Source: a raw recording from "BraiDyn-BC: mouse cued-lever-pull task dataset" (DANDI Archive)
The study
Water-restricted, head-fixed mice learned over 15 sessions to pull a lever with the right forelimb within 1 s of a tone and hold it for water. The collection of 25 mice links cortex-wide activity to movement and to behavioural change during learning; mice were also imaged at rest and under anaesthesia.

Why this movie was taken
It is one excerpt, not chosen for its content, from training day 8 (56 of 115 trials rewarded) of male VGluT1-Cre::Ai162 mouse VG1-GC#124, 111 days old. GCaMP6s in excitatory neurons reports population calcium, not single cells, through intact skull. Olfactory bulbs are at top, visual cortex at bottom, left hemisphere on left. Left panel: blue-excited fluorescence, fixed contrast. Right panel: blue minus violet dF/F, reducing blood-flow signals (some remain on vessels), against each pixel's 25th percentile in this clip, -4.8% black to +16.7% white. Each frame averages 9 raw frames, about 0.3 s; clip 0 to 59.4 s; scale not recorded. Tones (0.2 s): missed at 3.9, 9.4, 14.9, 51.3 s; successful pull at 36.7 s, water at 37.0 s. Many pulls and licks also occur outside tones, e.g. pulls at 22.5-23.0, 28.4-29.6, 42.3-43.7 and 45.8-47.4 s.

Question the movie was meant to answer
Does activity across dorsal cortex change around tones, pulls, licking, water or body movement, and if so where and when?

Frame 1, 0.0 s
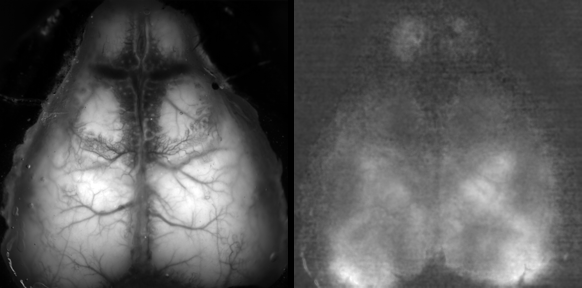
Excitatory neurons across the mouse's dorsal cortex are already active in a patchy, regional pattern before the first tone at 3.9 s. These VGluT1-lineage cells carry GCaMP6s, which brightens as spiking and synaptic input raise calcium. Each spot therefore pools many cell bodies and neuropil, and the indicator's slow decay smears events over about a second. The raw fluorescence shows both hemispheres and the olfactory bulbs through intact skull, with haemoglobin-filled vessels and the midline sinus absorbing light.

The areas normally work as a linked network: sensory regions receive thalamic input, frontal motor areas help drive forelimb and tongue movement, and retrosplenial and parietal cortex connect them. The experiment asks how this network changes around tones, pulls, licks and water in a half-trained animal.

Now calcium is highest in posterolateral cortex on both sides, in or near visual areas. It is also raised in oblique patches that probably cover limb and trunk somatosensory cortex, more strongly on the right. The bulbs are modestly raised, while frontal motor cortex sits near its baseline. With no tone yet, this probably reflects spontaneous activity, arousal or a small posture change. The right-sided bias could mean left-body input, but one frame cannot test that.

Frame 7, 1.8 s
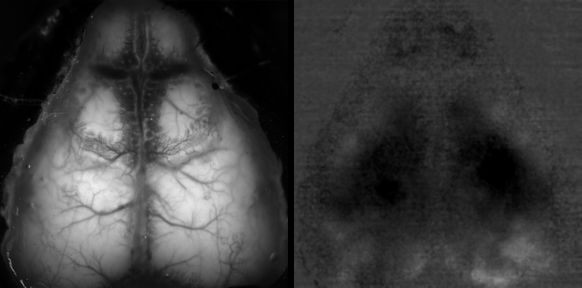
Excitatory activity withdraws from much of dorsal cortex over these 1.8 s. No tone, lick or pull is recorded here and body movement is below the session average, so the mouse is probably settling after something that ended earlier; a cue just before the clip cannot be excluded. The olfactory bulbs go first in the other direction: both brighten by 0.3 s, stay high to about 0.9 s, then fall to baseline or below by 1.5-1.8 s. Mitral and tufted cells express VGluT1, so this pulse may reflect a bout of sniffing, though breathing is not shown.

Frontal motor cortex sinks below baseline from about 0.9 s. The somatosensory patches fade more slowly, the right medial one lasting longest, then drop quickly between 1.2 and 1.8 s to a bilateral trough, deepest on the right. Posterior, probably visual, areas keep patchy activity.

The fading partly reflects slow GCaMP6s decay, but the fall below baseline suggests a shared lull in thalamic and recurrent drive as movement and arousal subside. Incompletely corrected blood flow after the earlier activity could deepen it.

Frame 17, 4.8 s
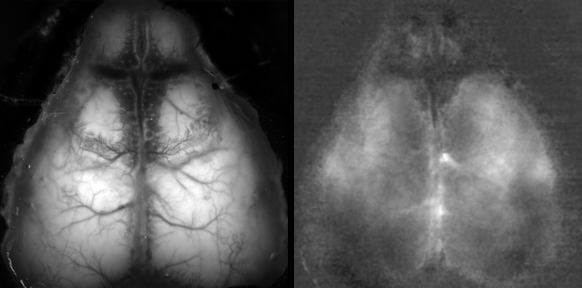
Cortex-wide excitatory activity stays low until the tone, then surges within about 0.3 s of it as the mouse starts to lick. Before the tone, probable visual areas brighten on both sides at 2.4 s, then shut down on both by 3.9 s. The somatosensory troughs persist, the left one tightly focal, so the lull continues even as its pattern shifts.

At 4.2 s calcium rises broadly, and by 4.8 s it concentrates in frontolateral and lateral cortex of both hemispheres. These sites lie where other work places tongue-jaw motor and sensory cortex (PMC6859494), and the lick sensor is touched from 4.3 to 5.1 s. Drive for tongue and jaw movement with its sensory feedback is therefore a likely source, with arousal or startle possibly added. The left somatosensory trough and both visual troughs fill more slowly. No timely pull followed this tone, so the response does not need a successful action, but one trial cannot separate tone from licking.

The sagittal sinus and its draining veins also light up abruptly, then the branches fade. This is too fast for typical neurovascular coupling, so movement or a venous pressure change probably left uncorrected signal, which may inflate the first broad rise.

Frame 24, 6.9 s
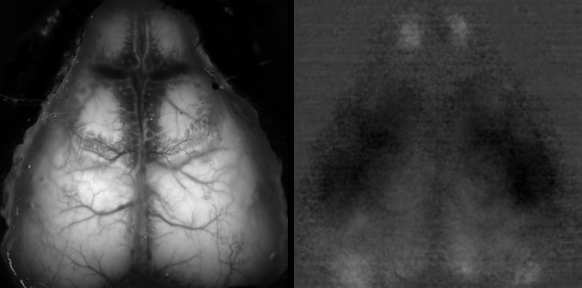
The tone-period surge passes from frontolateral to more medial and posterior cortex as licking ends, then ends in a lull. By 5.4 s excitatory activity fills probable limb and trunk somatosensory areas on both sides, around a brief pull at 5.5 s that comes too late to count. At 6.0 s it holds there, and toward parietal cortex, while frontal motor areas fade. Body movement is well above the session average from 4 to 6 s, so this order could reflect limb and posture feedback outlasting orofacial drive. The venous signal fades by 5.4-6.0 s while cortex stays bright, so the surge is not just vessel artefact.

From 6.0 to 6.6 s the surge collapses, frontal areas first. By 6.9 s lateral somatosensory cortex forms paired troughs, while patches of probable visual cortex stay raised. The bulbs instead brighten from 5.4 s, stay high to 6.6 s, then fade.

Body movement falls to 0.2 of average after 6 s, so the collapse probably marks the animal going still rather than the missed trial itself. Blood volume rising after the surge, if incompletely corrected, could deepen the troughs.

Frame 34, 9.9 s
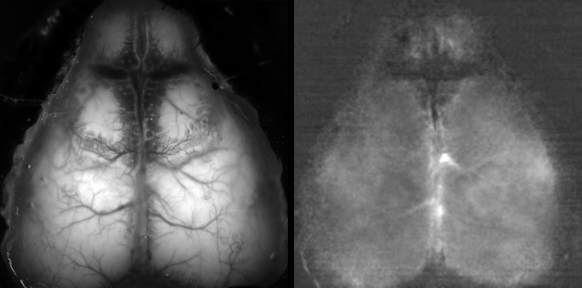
Excitatory cortex recovers from its lull in regional steps before the second tone, then rises almost everywhere within about half a second of it. By 7.8 s, while a tight trough persists in right somatosensory cortex, paired frontal motor patches stand out weakly, the right more strongly. By 8.4 s lateral patches, probably whisker or orofacial somatosensory cortex, follow and strengthen. By 9.0 s posterior, probably visual, cortex rises, mainly on the right. These steps reach only a few percent, with no lick or pull recorded and little body movement, so they could be small face or whisker movements or internal drive. The bulbs fall well below baseline from 8.4 to 9.3 s, probably a pause or change in sniffing.

After the 9.4 s tone both hemispheres brighten from 9.6 s, just before the first lick contact at 9.9 s, and the bulbs rebound. Tongue and jaw movement must begin before contact, so this early rise could be lick drive, a tone-linked startle or arousal response, or both. The sagittal sinus and its draining veins again brighten most, so movement or uncorrected blood signal may inflate this uniform rise.

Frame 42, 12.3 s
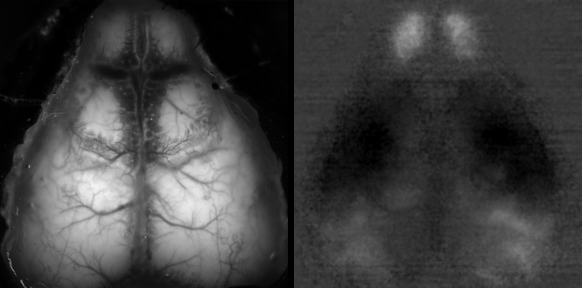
Excitatory cortex repeats the earlier course: the broad surge narrows onto medial and posterior cortex, then ends in a lull. The narrowing falls in a late pull bout, 10.5-11.2 s, after licking stops at 10.2 s. By 10.8 s probable limb and trunk somatosensory areas dominate on both sides and hold until 11.4 s while frontal motor and lateral cortex fade. The right side is stronger, the forelimb area by about 3 percentage points, although the right forelimb pulls and should drive the left hemisphere. Whole-body posture, or the left limb bracing, probably contributes. The venous signal has gone by 10.8 s, so this patterned activity is probably neuronal.

The bulbs rise by 10.8 s, peak near 11.4 s and stay raised at 12.3 s, more strongly than after the first tone. Sniffing could drive this, but breathing is not shown.

Between 11.4 and 12.0 s, frontal and lateral areas drop below baseline, deepening by 12.3 s into paired troughs near probable forelimb and orofacial sensorimotor cortex. Visual patches outlast them.

Bulb rise and cortical collapse follow both tones at similar delays, about 1.4 and 2-2.6 s, but both tones were also followed by licking and a late pull, so tone and movement timing remain tied together.

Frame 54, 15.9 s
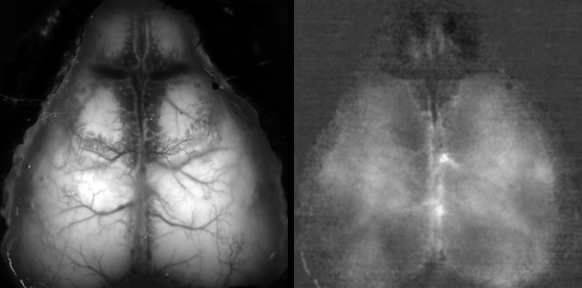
A third tone, at 14.9 s, finds excitatory cortex quiet and is followed by another bilateral surge, again together with licking (15.2-15.6 s). A tone that prompts orienting and a lick attempt would explain this, though the calcium cannot split cue from movement. The paired troughs shift posterolaterally at 12.9 s and largely fill by 13.8 s as visual activity fades. Small lateral patches, probably whisker somatosensory cortex, rise on both sides at 13.8-14.1 s; the left weakens by 14.7 s while the right stays slightly raised. No lick or pull is recorded then, so they form a separate event, perhaps a brief whisker or face movement.

By 15.3 s nearly all cortex is active, and at 15.9 s lateral and central sensorimotor areas are stronger still, while medial frontal and parts of visual cortex lag. The sinus and its veins also brighten further, so vascular or motion signal probably still inflates the rise.

The bulbs fall deeply by 14.1-14.7 s, before the tone, then partly recover, as around the second tone. These three tones are 5.5 s apart, so anticipation or a slow internal rhythm could contribute. An unseen tone before the clip could also explain its opening activity, which I called spontaneous.

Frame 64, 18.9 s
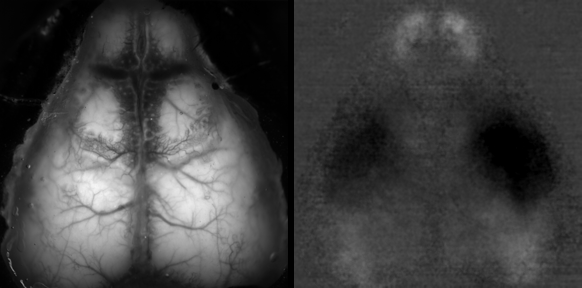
The third surge lasts longer than the first two because the mouse keeps moving: after licking it pulls the lever, too late for reward, from 16.3 to 17.4 s. Excitatory cortex stays broadly active through 16.8 s. By 17.4 s frontal motor and lateral cortex fade, while probable limb and trunk somatosensory, parietal and visual areas strengthen on both sides, as limb and posture feedback would predict. These posterior areas fall back only partly by 18.0 s, after the pull ends, then drop quickly, leaving troughs by 18.9 s over probable forelimb and orofacial sensorimotor cortex, deepest on the right. Visual patches again outlast them.

The bulbs switch from low to bright by 16.5 s, are strongest around 16.8-17.7 s, and fade as cortex collapses, which would fit a sniffing bout.

Collapse comes about 3-4 s after this tone, later than before, so it appears to follow the end of movement rather than a fixed delay from the cue. The sinus signal vanishes at 16.5 s and returns at 16.8-17.4 s, during pulling and without a new tone, suggesting movement or pressure changes rather than a direct tone effect.

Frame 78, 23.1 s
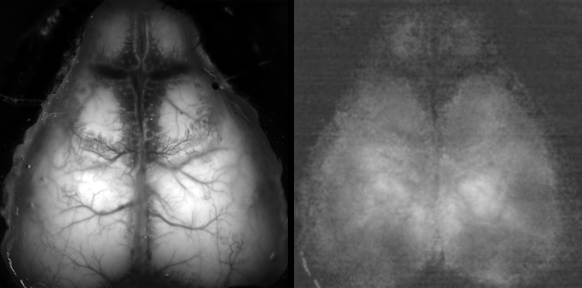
Excitatory cortex now runs the whole surge-and-collapse sequence with no tone, so the tone is not required; a self-initiated action bout fits. The surge comes with a lick contact at 19.8 s and a brief pull at 20.6 s. At 19.5 s paired frontolateral patches, probably motor cortex, begin to rise, just before lick contact, while the somatosensory troughs refill and the bulbs are low. By 20.1 s activity is cortex-wide, strongest in right limb cortex; at 21.0 s frontal areas fade while limb and trunk somatosensory, parietal and visual areas hold and the bulbs are near their peak. By 21.6 s it has collapsed.

A second surge is under way at 22.5 s, as lever pulling and licking start together, and by 23.1 s is strongest in probable limb and trunk somatosensory cortex, with midline retrosplenial cortex also raised. A right-forelimb pull should favour the left hemisphere; the left forelimb area is only slightly stronger and the right hindlimb or trunk focus exceeds the left, suggesting whole-body posture or arousal contributes.

The sinus and its veins flare early in both surges, then fade while cortex stays active, so movement or pressure artefact may inflate the onsets but not the later patterns.

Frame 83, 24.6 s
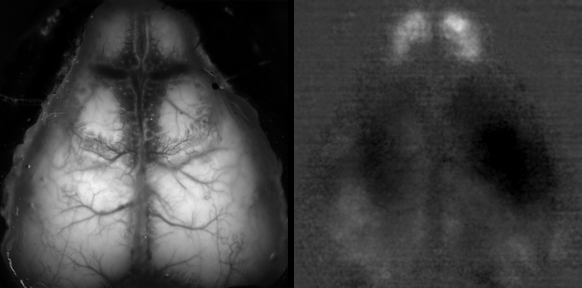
Excitatory cortex shuts down soon after the pull bout ends at 23.0 s, following the same course as the earlier surges. Retrosplenial cortex fades first, while the probable limb and trunk somatosensory focus on the right peaks at 23.4 s and holds to 23.7 s, outlasting the pulling. This could be sensory feedback, posture adjustment or slow GCaMP6s decay. The right-sided focus again lies opposite the left body, so it is not simply the pulling forelimb's signal.

Frontal cortex dims by 23.7 s, and between 24.0 and 24.6 s the collapse spreads medially and backward, leaving paired troughs over probable forelimb and orofacial sensorimotor cortex, much deeper on the right. Such a fast fall suggests that drive stops abruptly, perhaps with local inhibition. The veins turn dark by 24.0 s, so rising blood volume may deepen the troughs. Weak visual patches outlast them.

The bulbs switch on at 23.4 s, are strongest near 24.0 s and stay bright through the collapse, so their drive, probably sniffing, is separate from cortical activity.

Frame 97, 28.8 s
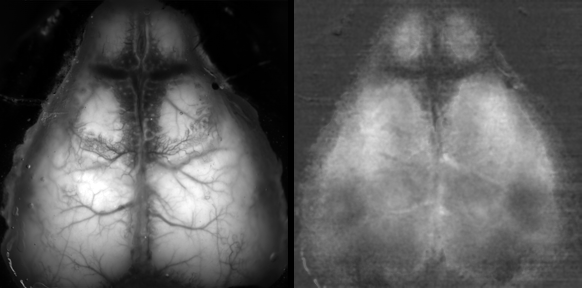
Excitatory cortex leaves its lull twice here, in a short surge around a brief pull at 25.6 s and a stronger one around the 28.4-29.6 s pull bout, both without a tone. At 25.2 s faint frontal patches appear on both sides while somatosensory troughs tighten. By 25.5-25.8 s calcium rises across frontal, forelimb and then posterior cortex as the sinus and veins flare, and by 26.4 s most of it has gone. The lever was pulled only briefly, which may be why the surge is small and short.

Paired frontal, probably motor, patches return at 26.7 s without a recorded pull and shrink by 27.3 s. At 27.6 s frontal, midline retrosplenial and lateral whisker patches rise on both sides, about 0.8 s before the next pull, while limb and probable visual areas stay deeply suppressed. This order fits preparation, and cortex-wide activity is known to precede self-initiated lever pulls in mice (PMC9671502), but the patches at 26.7 s show that it does not always lead to one.

During pulling and licking at 28.8 s, frontolateral sensorimotor cortex is strongest on both sides, as expected if tongue and jaw drive joins a right-forelimb signal. Venous flare may inflate this.

The bulbs nearly shut off, recover, shut off again, then rebound at 28.8 s, probably following intermittent sniffing.

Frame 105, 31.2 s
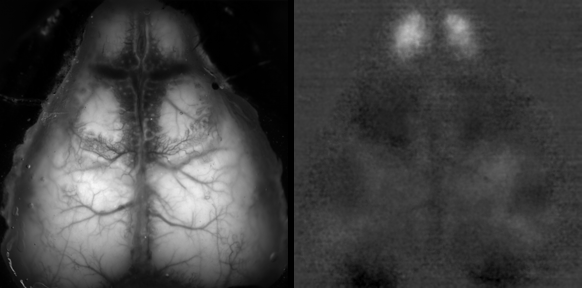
Excitatory cortex carries this pull bout through the usual course, moving from frontolateral sensorimotor areas to probable limb and trunk somatosensory cortex, then shutting down. At 29.1 s, mid-pull, calcium peaks frontolaterally, with a stronger focus on the left. That bias fits right-forelimb drive or feedback, though the strong right-sided response still points to wider movement or arousal. By 29.7 s, as pulling ends, paired oblique somatosensory bands dominate while frontal areas fade. They persist to 30.3 s, after the venous flare has gone, so feedback, posture change or indicator decay probably sustains them.

A lateral patch, probably whisker cortex, stays comparatively low on both sides, so the surge is selective. Between 30.3 and 31.2 s most cortex collapses, with the frontal trough deeper on the left. The most posterior visual cortex also falls below baseline, so visual activity does not always outlast the surge.

The bulbs dip at 29.1 s, then climb to a peak near 30.9 s as cortex quiets, again suggesting a separate drive, probably sniffing.

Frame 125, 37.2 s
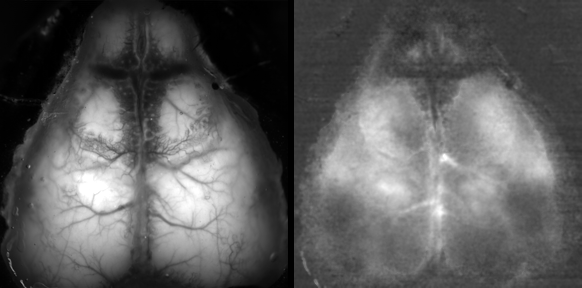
Excitatory cortex reaches the only rewarded trial from a lull, then surges as the mouse licks, pulls and receives water. By 31.8-32.1 s the collapse deepens into large paired somatosensory troughs and posterior visual suppression. A moderate cortex-wide surge follows at 32.4 s, with a lick contact at 32.4 s and a brief pull at 32.6 s. The veins flare at once, and probable forelimb, limb and trunk areas peak near 33.0 s. It fades by 34.2 s, lasting longest in right, probably parietal and visual, cortex, while the bulbs stay bright.

By 36.0-36.3 s the bulbs are low and posterior cortex is deeply suppressed, but frontal and lateral, probably whisker or orofacial, patches are raised on both sides. The tone comes only at 36.7 s, so this is not a cue response; it may be face movement or preparation, since licking starts at 36.6 s.

At 37.2 s, after the pull and water at 37.0 s, frontolateral cortex is strongly active on both sides, plausibly tongue and jaw drive with feedback. A brighter left hindlimb or trunk focus could reflect the right-sided action or posture. Flaring veins and overlapping tone, lick, pull and water prevent isolating reward.

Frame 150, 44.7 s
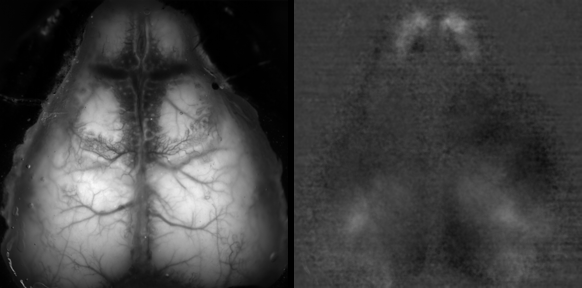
Excitatory cortex stays engaged for over 4 s after the water, longer than any other surge, as licking continues to 39.6 s and a pull bout runs from 38.8 to 40.6 s. By 38.1-38.4 s the venous flare has gone and activity condenses into matching foci in probable hindlimb or trunk somatosensory cortex. Their symmetry favours whole-body feedback. As pulling resumes, the left probable forelimb area becomes much stronger than the right at 39.0 s, about 16 against 11% above baseline, which fits the right forelimb's drive and feedback. By 39.6 s the right side has caught up and by 40.8 s it dominates, so the pull soon recruits both sides, or the body shifts.

The bulbs brighten through 39.6-40.8 s and peak near 41.1 s, possibly through sniffing around the water, then fade toward their rims by 44.1-44.7 s.

A new pull bout at 42.3 s, with licks from 42.5 s, starts with a venous flare and modest calcium. Cortex then surges broadly at 42.6-42.9 s, strongest in forelimb areas, and shifts to limb, trunk and parietal cortex by 43.5 s. By 44.7 s it has collapsed, deepest in right lateral sensorimotor areas, while posterolateral, probably visual or parietal, patches persist.

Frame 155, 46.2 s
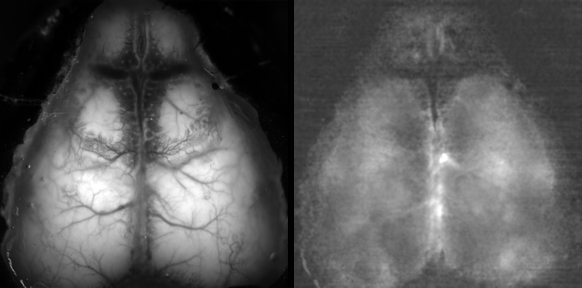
Excitatory cortex moves from its lull into another untoned surge as pulling and licking resume at 45.8 s. Until 45.3 s a lateral sensorimotor trough persists, clear on the right and shallow on the left, while left, probably visual, cortex brightens at 45.0-45.3 s, a posterior change with no recorded action. At 45.6 s the sinus and its draining veins flare while cortex rises only modestly. Lateral sensorimotor calcium then builds on both sides at 45.9 s and strengthens by 46.2 s as the vein branches fade. This order suggests a movement or pressure change at bout onset, with GCaMP6s reporting recruited activity slightly later. Medial frontal cortex lags, and foci in right lateral somatosensory and posterior visual cortex argue for whole-body drive or arousal beyond the right forelimb, while the lateral activity also fits licking.

The bulbs brighten broadly with the venous flare, then weaken by 46.2 s, so this pulse may be partly artefact rather than sniffing.

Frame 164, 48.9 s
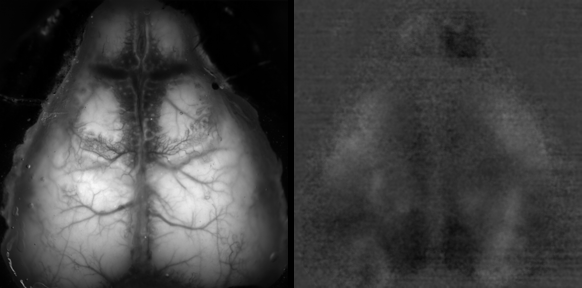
Excitatory cortex carries this pull bout through the familiar hand-over from broad sensorimotor drive to limb and trunk areas, then shuts down, but with a different ending. At 46.8 s, as the sinus flare fades, calcium is high across both hemispheres. By 47.1-47.4 s frontal areas dim while oblique bands in probable limb, trunk and parietal cortex strengthen, more on the right, with probable whisker cortex lower beside them. These bands outlast pulling at 48.0 s, as feedback, posture change or slow indicator decay could explain, and largely fade by 48.6 s.

The deepest troughs now lie in posteromedial, probably visual and retrosplenial, cortex. Frontolateral patches instead rise on both sides at 48.3-48.6 s and hold. No lick contact is recorded after 46.5 s and body movement is low, so they are not ordinary spout licking; jaw or face movement without contact, or internal drive, remains possible.

The bulbs brighten from 46.8 s, after the main flare, and peak around 47.4-48.0 s, so this pulse is less likely to be artefact. By 48.9 s the right bulb falls below baseline while the left stays near it; unequal nostril airflow or residual blood signal could cause this.

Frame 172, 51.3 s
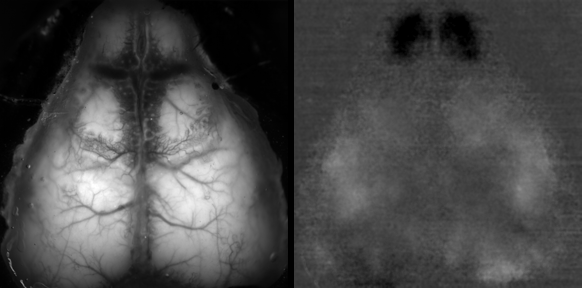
Excitatory cortex climbs out of its lull gradually, by region, before the tone at 51.3 s, so this build-up is not a response to that tone. The frontolateral patches fade by about 49.8 s while lateral areas further back, probably whisker somatosensory cortex, rise on both sides and strengthen steadily to 51.3 s. Weaker paired frontal motor patches join by 51.0 s, more strongly on the right. Probable visual cortex is suppressed, deepest on the left at 49.8-50.4 s, then refills, while a small focus in right posterior visual cortex grows. No venous flare accompanies this, which favours real neuronal activity.

Both bulbs fall far below baseline by 49.8-50.1 s and stay there. The right merely led, so lasting unequal nostril airflow now seems unlikely. In rodents active whisking and sniffing often go together; lateral cortex rising while the bulbs fall therefore fits face movement or internal drive better than active exploration.

A similar state preceded the second and third tones and probably marks quiet waiting, perhaps with anticipation.

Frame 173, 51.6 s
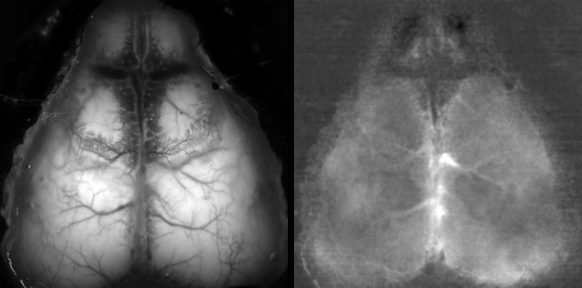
Excitatory cortex leaves quiet waiting and enters another broad surge within about 0.3 s of the missed 51.3 s tone, as licking begins at 51.6 s. Calcium rises across both hemispheres, while probable limb, trunk and parietal areas lag. The earlier foci in lateral and right posterior visual cortex merge into this wider activity, the visual one still standing out.

All four missed tones have now been followed by such a rise, and all four also by lick contacts within about 0.5 s. Because this tone comes long after the 5.5 s series, a fixed rhythm explains the pairing less well. The tone therefore probably can start the sequence, by arousal, orienting or prompting the mouse to lick for expected water, although untoned surges show that it is not required. Which part of the cortical rise belongs to hearing the cue and which to tongue and jaw movement cannot be separated here.

The sagittal sinus and its draining veins brighten most, too abruptly for typical neurovascular coupling. A small movement or pressure change at bout onset probably contributes, and may inflate the moderate, fairly uniform cortical rise. The bulbs recover from their deep low only to near or below baseline, with streaks along nearby vessels, so renewed sniffing cannot be separated from artefact.

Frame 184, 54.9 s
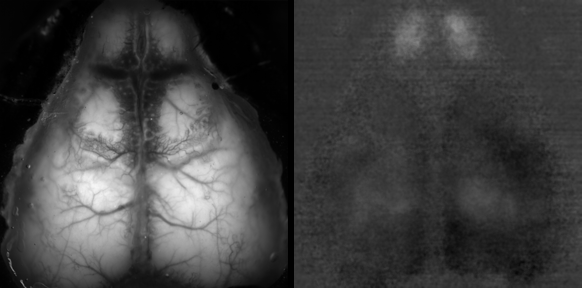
Excitatory cortex runs the fourth missed-tone surge through the same hand-over and shutdown, with licking to 52.2 s and a brief pull at 53.0 s that comes too late for water. At 52.2 s calcium is highest in frontolateral and lateral areas on both sides, consistent with tongue and jaw drive, with a brief focus at the far right edge. That focus could be secondary somatosensory or auditory cortex, but its identity is uncertain. By 52.8 s probable limb and trunk areas strengthen, around the pull; by 53.4-53.7 s they form paired oblique bands, stronger on the right, while frontal and probable whisker cortex dim. The venous flare has gone by then, so neuronal activity, probably feedback or posture adjustment plus indicator decay, sustains the bands.

By 54.9 s most cortex has collapsed, deepest in right lateral sensorimotor and posteromedial, probably visual, areas. Only a weak trunk or parietal focus lasts on the right.

The bulbs switch on by 52.8 s, about 1.5 s after the tone, peak at 53.4-53.7 s and outlast the cortex. That delay resembles earlier trials and fits sniffing that begins after an orienting or arousal response, though breathing is not shown.

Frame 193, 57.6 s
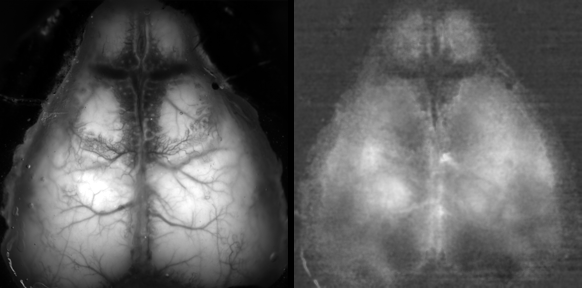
Excitatory cortex passes through quiet waiting into another broad surge, with no tone but with a self-initiated pull at 56.6-57.1 s and licking from 56.7 s. By 55.2 s paired lateral sensorimotor troughs sharpen and visual cortex is suppressed. Weak patches, probably lateral somatosensory or parietal cortex, then rise on both sides from 55.8 s and persist at 56.4 s while the bulbs are low. Bulb activity recovers on the right first, the reverse of 48.9 s, so side differences seem transient.

At 56.7 s the sinus and draining veins flare while cortex rises only modestly; lateral sensorimotor calcium builds by 57.0 s and strengthens by 57.6 s as most vein branches fade. This repeats the 45.6 s order, and both flares coincide with the start of pulling and licking, so a movement or pressure change at bout onset is likely. Two left foci, probably forelimb and hindlimb or trunk cortex, now stand out, the hindlimb or trunk one clearly stronger than its right partner; right-sided limb or trunk feedback after the pull is plausible. Medial frontal and visual areas lag, so recruitment is selective. The bulbs brighten by 57.6 s, perhaps as sniffing resumes.

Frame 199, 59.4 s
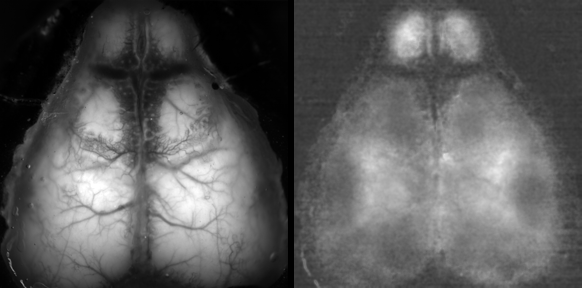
Excitatory cortex carries this self-initiated surge into its limb and trunk phase, recruiting individual limb areas in turn while the mouse licks to 58.3 s and pulls again from 58.8 s. The left focus in probable hindlimb or trunk cortex peaks at 57.9 s, and its right counterpart catches up by 58.2-58.5 s. The left probable forelimb focus is strongest at 58.8-59.1 s, as the right forelimb resumes pulling, then dims as a matching right focus stands out at 59.4 s. The left forelimb peak fits right-forelimb drive and feedback; the switching between sides suggests posture shifts or left-limb bracing as well. Body movement is the highest of the clip in these last seconds.

Frontal areas fade by 59.4 s and probable whisker cortex forms paired troughs beside the still-active bands, while posteromedial visual cortex partly refills. The clip ends, still in the pull, before any full collapse.

The bulbs stay moderate until 58.5 s, then climb steeply to 59.4 s. The brightening I linked to sniffing at 57.6 s was therefore not the main pulse, which again comes as frontal cortex quiets.

